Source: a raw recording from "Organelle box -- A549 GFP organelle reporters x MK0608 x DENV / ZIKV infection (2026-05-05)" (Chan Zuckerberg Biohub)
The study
Live human A549 lung adenocarcinoma cells carrying one GFP organelle marker and one mCherry virus reporter are imaged every 6 h, with or without dengue or Zika virus, and with the antiviral MK-0608 or its solvent DMSO.

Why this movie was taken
It is one of 16 fields of well E2, the uninfected, DMSO vehicle control, collected for comparison with uninfected MK-0608 and Zika-infected DMSO wells. Fields may overlap and are not independent replicates. Top left: GFP-SEC61B, marking endoplasmic reticulum (maximum projection, possibly not the cells' whole depth). Top right: label-free phase, one plane. Bottom left: mCherry pAL17, a Zika translocation sensor; from general knowledge, not the record, such sensors are anchored in the endoplasmic reticulum and move into the nucleus when cut by viral protease. Bottom right: merge, GFP green, mCherry magenta. Four frames, at 0, 6, 12 and 18 h after the first; 0.353 µm per pixel. Contrast is fixed, gamma 0.7, and the brightest parts can saturate. No bleaching, drift or focus correction. Cells can move, divide or detach unseen between frames.

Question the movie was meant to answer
Without virus or antiviral, how do the cells, the endoplasmic reticulum marker and the sensor's distribution look over 18 h, and does anything change?

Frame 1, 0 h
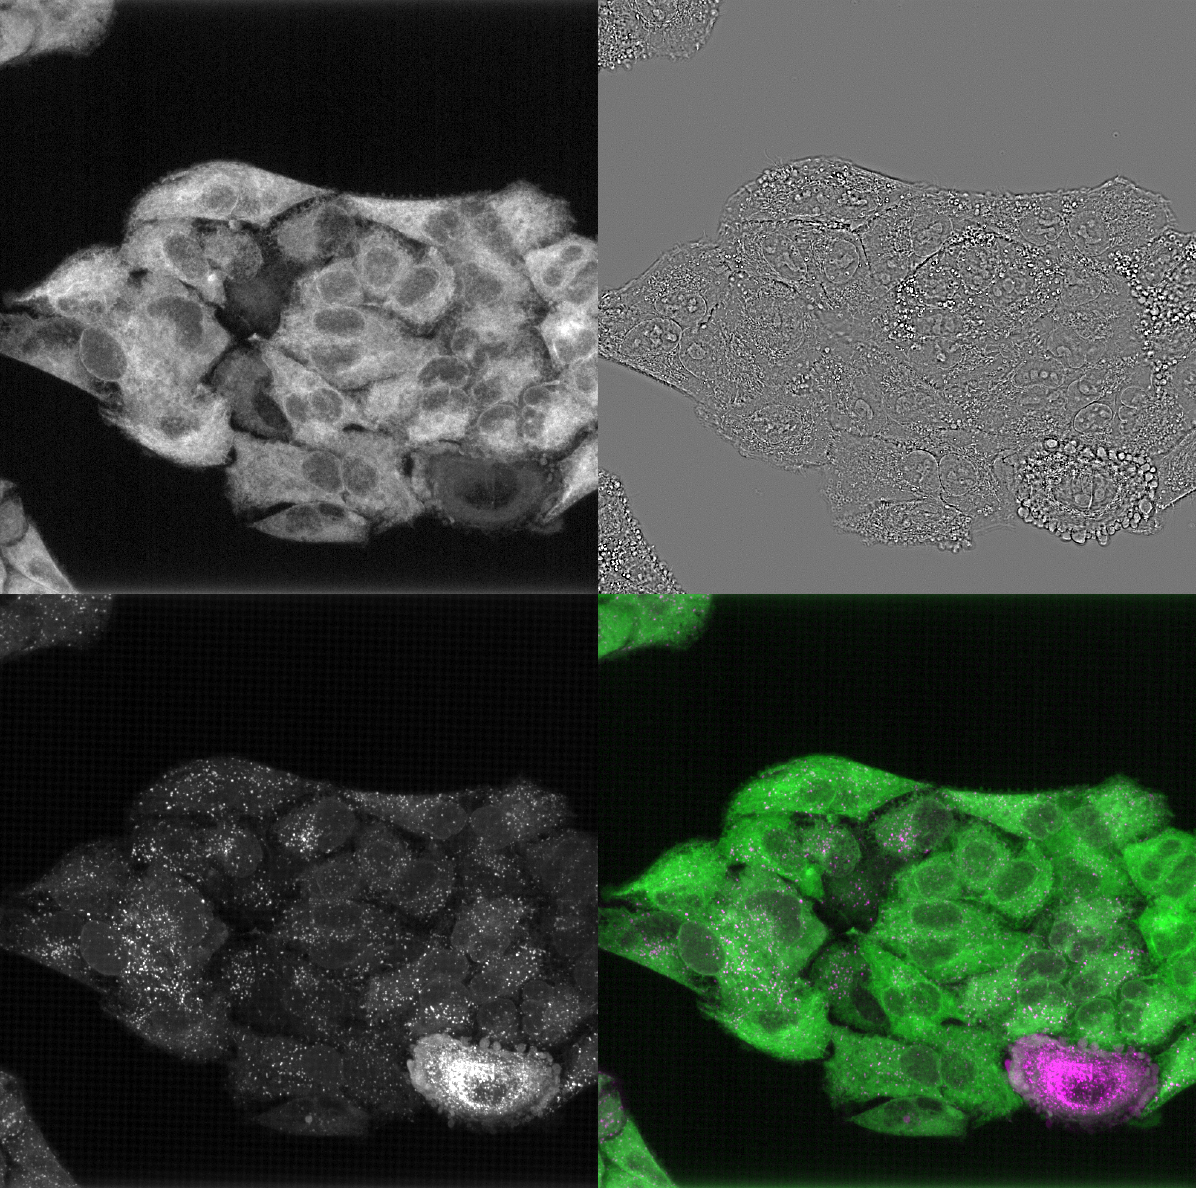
These A549 cells form a cohesive epithelial island with free edges, and each carries two reporters. GFP-SEC61B sits in the endoplasmic reticulum (ER) membrane, part of the channel through which new secretory and membrane proteins enter. Flaviviruses replicate on this membrane. The Zika sensor should stay tethered there and release mCherry to the nucleus only when viral protease cuts it, as a similar ER-anchored reporter does (PMC9640912). With no virus and only DMSO, this well tests how the cells and reporters behave on their own.

The ER now looks ordinary in most cells: it fills the cytoplasm, continues around nuclei as a thin rim and leaves nuclear interiors darker. A few cells are dim, probably because they express less SEC61B. The sensor gives a faint signal across cells, including nuclear areas, plus many cytoplasmic puncta. The puncta may be lysosomes or aggregates, as mCherry stays fluorescent in lysosomes (PMC3931630). Nuclei are about as bright as the surrounding cytoplasm (ratio near 0.9), so I see no clear translocation, and this faint nuclear signal sets the baseline.

One cell at the lower margin differs: it is covered in blebs, very rich in sensor and poor in SEC61B. Its darker centre is a nuclear area that still has an outline and nucleolus-like bodies, split by a thin line that also carries SEC61B. That line is therefore more likely ER membrane, in a deep nuclear fold or between two apposed nuclei, than a metaphase plate, which excludes ER. The cell may be stressed, dying or only transiently blebbing, perhaps just after division. Infection cannot explain it here.

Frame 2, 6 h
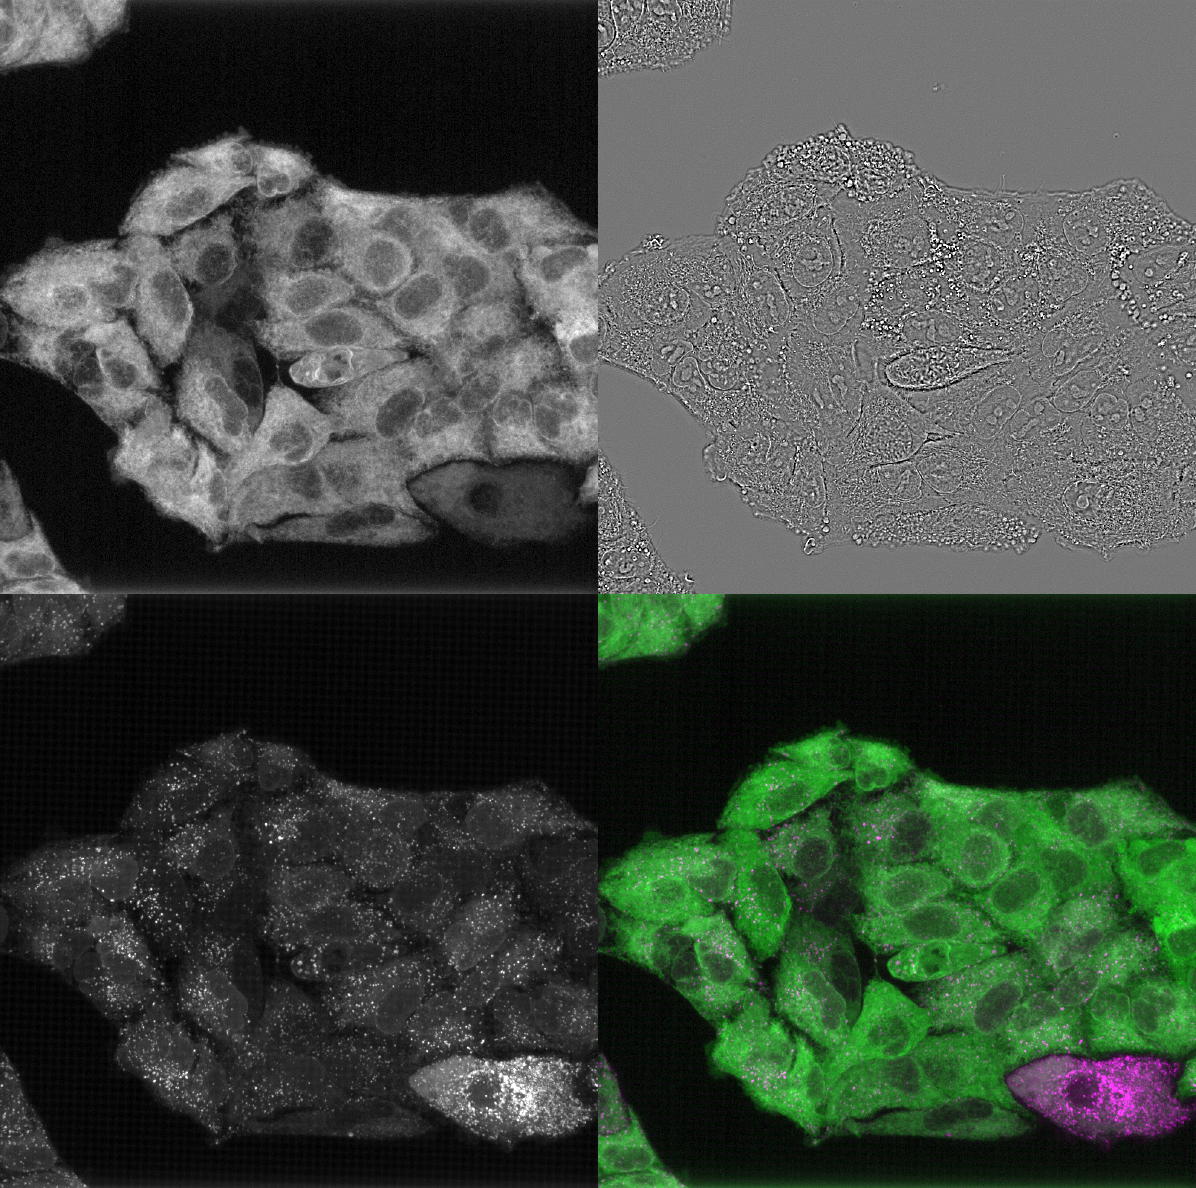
The sensor-rich cell has recovered a flat, interphase form, so my earlier suggestion that it was dying now looks unlikely. Its blebs are gone, a nucleus with a prominent nucleolus lies about where the divided nuclear area was, and the cell has spread along the margin. I favour reversible blebbing followed by respreading: its sensor-rich area and total sensor have not fallen by half, and no second sensor-rich cell has appeared. A daughter that left the field cannot be excluded. A darker patch at its far end contains almost no sensor and no clear nucleus, so it is no evidence of a sister. Its abundant sensor fills the cytoplasm and leaves the nucleus dark, as expected for uncut sensor.

The island also remodels as its cells migrate and grow. In a central group of four granule-rich cells, the nuclei have enlarged from about 120 to 175 µm² on average, which fits growth through interphase, with some flattening. At the upper edge, smaller, blebby cells now sit where one broad cell lay, perhaps after division or by rearrangement. Near the centre, one cell has become compact and spindle-shaped and has pulled away from its neighbours, leaving a nearly empty gap; its ER is broken up by dark, vacuole-like spaces, so it may be stressed or detaching.

Elsewhere the ER still surrounds nuclei and fills cytoplasm, and sensor puncta persist without clear nuclear accumulation.

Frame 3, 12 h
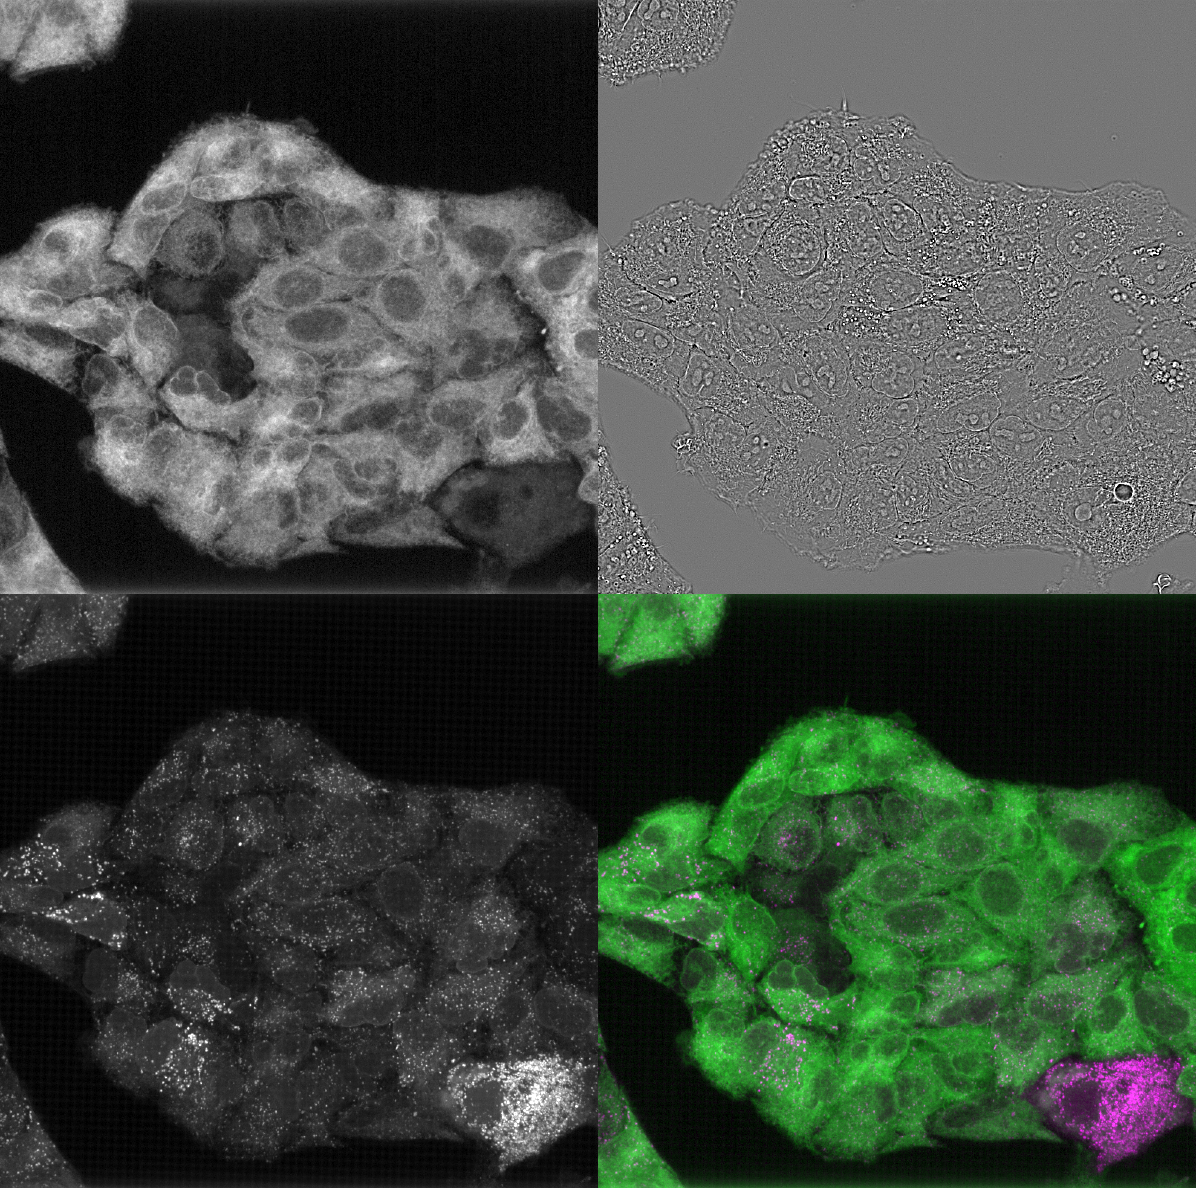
The island keeps growing and rearranging as an uninfected epithelium should: marginal cells advance, rounding out the lower and upper edges, while interior cells slide past one another. The four granule-rich central cells are still four, and their nuclei have enlarged a little more, to about 190 µm². Elsewhere several small nuclei lie close together, including a pair in the lower interior, possibly daughters of unseen divisions.

The compact spindle-shaped cell is no longer recognizable; it may have respread, divided or detached. The gap beside it has closed, with ER-rich cytoplasm now filling the place. The SEC61B-poor patch nearby is a different thing: phase shows cell texture across it, and dim cells were there from the start, so it is weak expression or thin cytoplasm. Beside it, one cell has a deeply lobed nucleus outlined by ER, perhaps from abnormal division or mechanical squeezing; a lobed nucleus was already nearby at 6 h.

The sensor-rich cell has drawn in its tapered end but keeps its nucleus dark, so its sensor still looks uncut. A round body about 6 µm across has formed beside the nucleus; it excludes SEC61B, so a vacuole or lipid droplet is possible. Elsewhere, sensor puncta now gather into larger, brighter clumps in a few cells on the island's left side, probably through lysosomal accumulation or aggregation, while they thin out in the rest of the island. No nucleus shows clear translocation.

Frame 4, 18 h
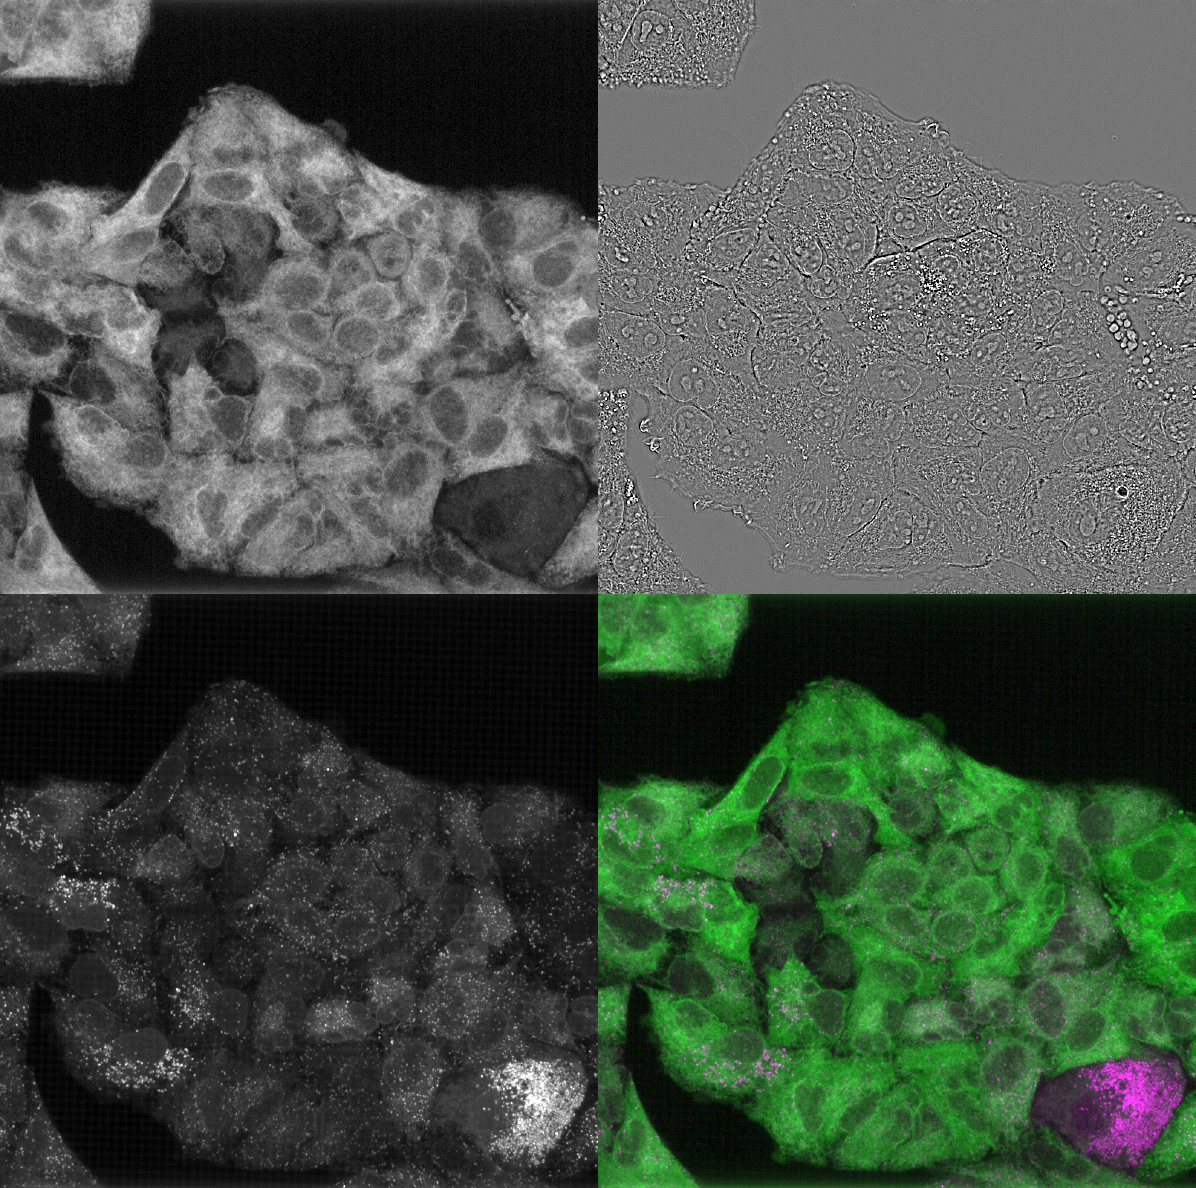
The uninfected island has divided as well as spread. Within the central granule-rich group, where four large nuclei lay at 12 h, six or seven smaller, rounder nuclei now crowd together, averaging about 110 µm² instead of 190. Four nuclei that enlarge over 12 h and are then replaced by more, smaller ones in the same patch are best explained by divisions between frames, with some crowding, though no mitosis was caught. Marginal cells on the left have spread into the surrounding space, narrowing the lower bay to a cleft whose upper end now meets the neighbouring colony, while the upper edge has drawn into a point. The SEC61B-poor patch persists with nucleated dim cells in it, as low expression predicts. Lobed nuclei remain nearby and elsewhere, so abnormal nuclear shape here does not require infection.

The sensor-rich cell has become more compact and packed its sensor to one side, leaving the nuclear region outside the dense mass and still without nuclear filling. Its round inclusion has shrunk to about 3 µm. Clumped puncta persist in left-side cells, yet in the rest of the island puncta have dropped to about half their number at 0 h while the diffuse signal held steady, perhaps through turnover or sharing between daughters; changed focus is also possible. A few interior cells show a more diffuse signal, without convincing nuclear filling. Over 18 h, then, cells grow, divide and move and sensor puncta redistribute, while the ER stays broadly ordinary and translocation remains at background.

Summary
These A549 cells act as a growing, dividing, motile epithelial sheet. GFP-SEC61B marks the endoplasmic reticulum (ER) membrane, and the sensor should stay anchored there unless viral protease frees it to enter nuclei. At 0 h the ER filled the cytoplasm and outlined nuclei, while the sensor formed many cytoplasmic puncta over a faint background. One sensor-rich, SEC61B-poor cell was blebbing around a nuclear area split by a membrane-bearing line. By 6 h it had flattened around a dark nucleus without losing half its sensor, so reversible blebbing fits better than a metaphase cell, although an unseen division cannot be excluded. A compact cell with vacuole-like spaces near the centre at 6 h was unrecognizable by 12 h, and the gap beside it had closed. From 0 to 18 h cells spread from about 54% to 74% of the field. In one granule-rich group, four nuclei enlarged from about 120 to 190 µm² by 12 h, and six or seven smaller ones replaced them by 18 h, which implies division between frames. By 18 h the left margin had met a neighbouring colony. Sensor puncta clumped in some left-side cells at 12 and 18 h but became sparser elsewhere. ER organization stayed broadly ordinary.

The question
Largely answered for this field. All four frames show largely intact, adherent cells with ordinary cytoplasmic and perinuclear ER and no convincing nuclear sensor accumulation: nuclei stayed at about 0.8 to 0.9 of the nearby cytoplasm. In one Zika-infected field of the same experiment, selected nuclei reached about 3 times their cytoplasm at 12 h and 8 times at 18 h, and SEC61B gathered into bright masses beside nuclei, so the absence of both here is meaningful. What changes is cell number, position and crowding, puncta distribution, and the shape and sensor placement of the sensor-rich cell. Faint nuclear signal is present from the start, so it is the baseline and may include cytoplasm above or below the nucleus. This is one field with 6 h gaps, so division and death rates cannot be measured, and without untreated cells it cannot show whether DMSO itself has an effect.

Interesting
1. The sensor-rich cell kept little SEC61B throughout, and a round inclusion appeared in it by 12 h (about 6 µm, excluding SEC61B) and shrank to about 3 µm by 18 h, when its sensor lay to one side. Heavy expression may overload its ER or lysosomes. Confidence is low, with one cell. Sort cells by sensor level, stain for ER stress, lysosomes and lipid, and image every 10 minutes.

2. Sensor puncta clumped in a few left-side cells by 12 h while their number elsewhere in the island roughly halved over 18 h. Lysosomal build-up of degradation-resistant mCherry is plausible for the clumps, as is aggregation; turnover, sharing at division or focus could explain the thinning. The redistribution is fairly certain, its cause is not. Test with LAMP1 or LysoTracker co-imaging, with lysosomal inhibitors, and by following puncta through divisions.

3. Several nuclei looked lobed or closely paired, outlined by ER (clearest at 12 h). This could reflect faulty division, squeezing or simply overlapping nuclei, and would confuse infection-related scoring, since nuclei in the infected field are also indented. The shapes are fairly certain, the cause is not. Use a DNA and lamin label with frequent three-dimensional imaging, and compare sparse with crowded cells.

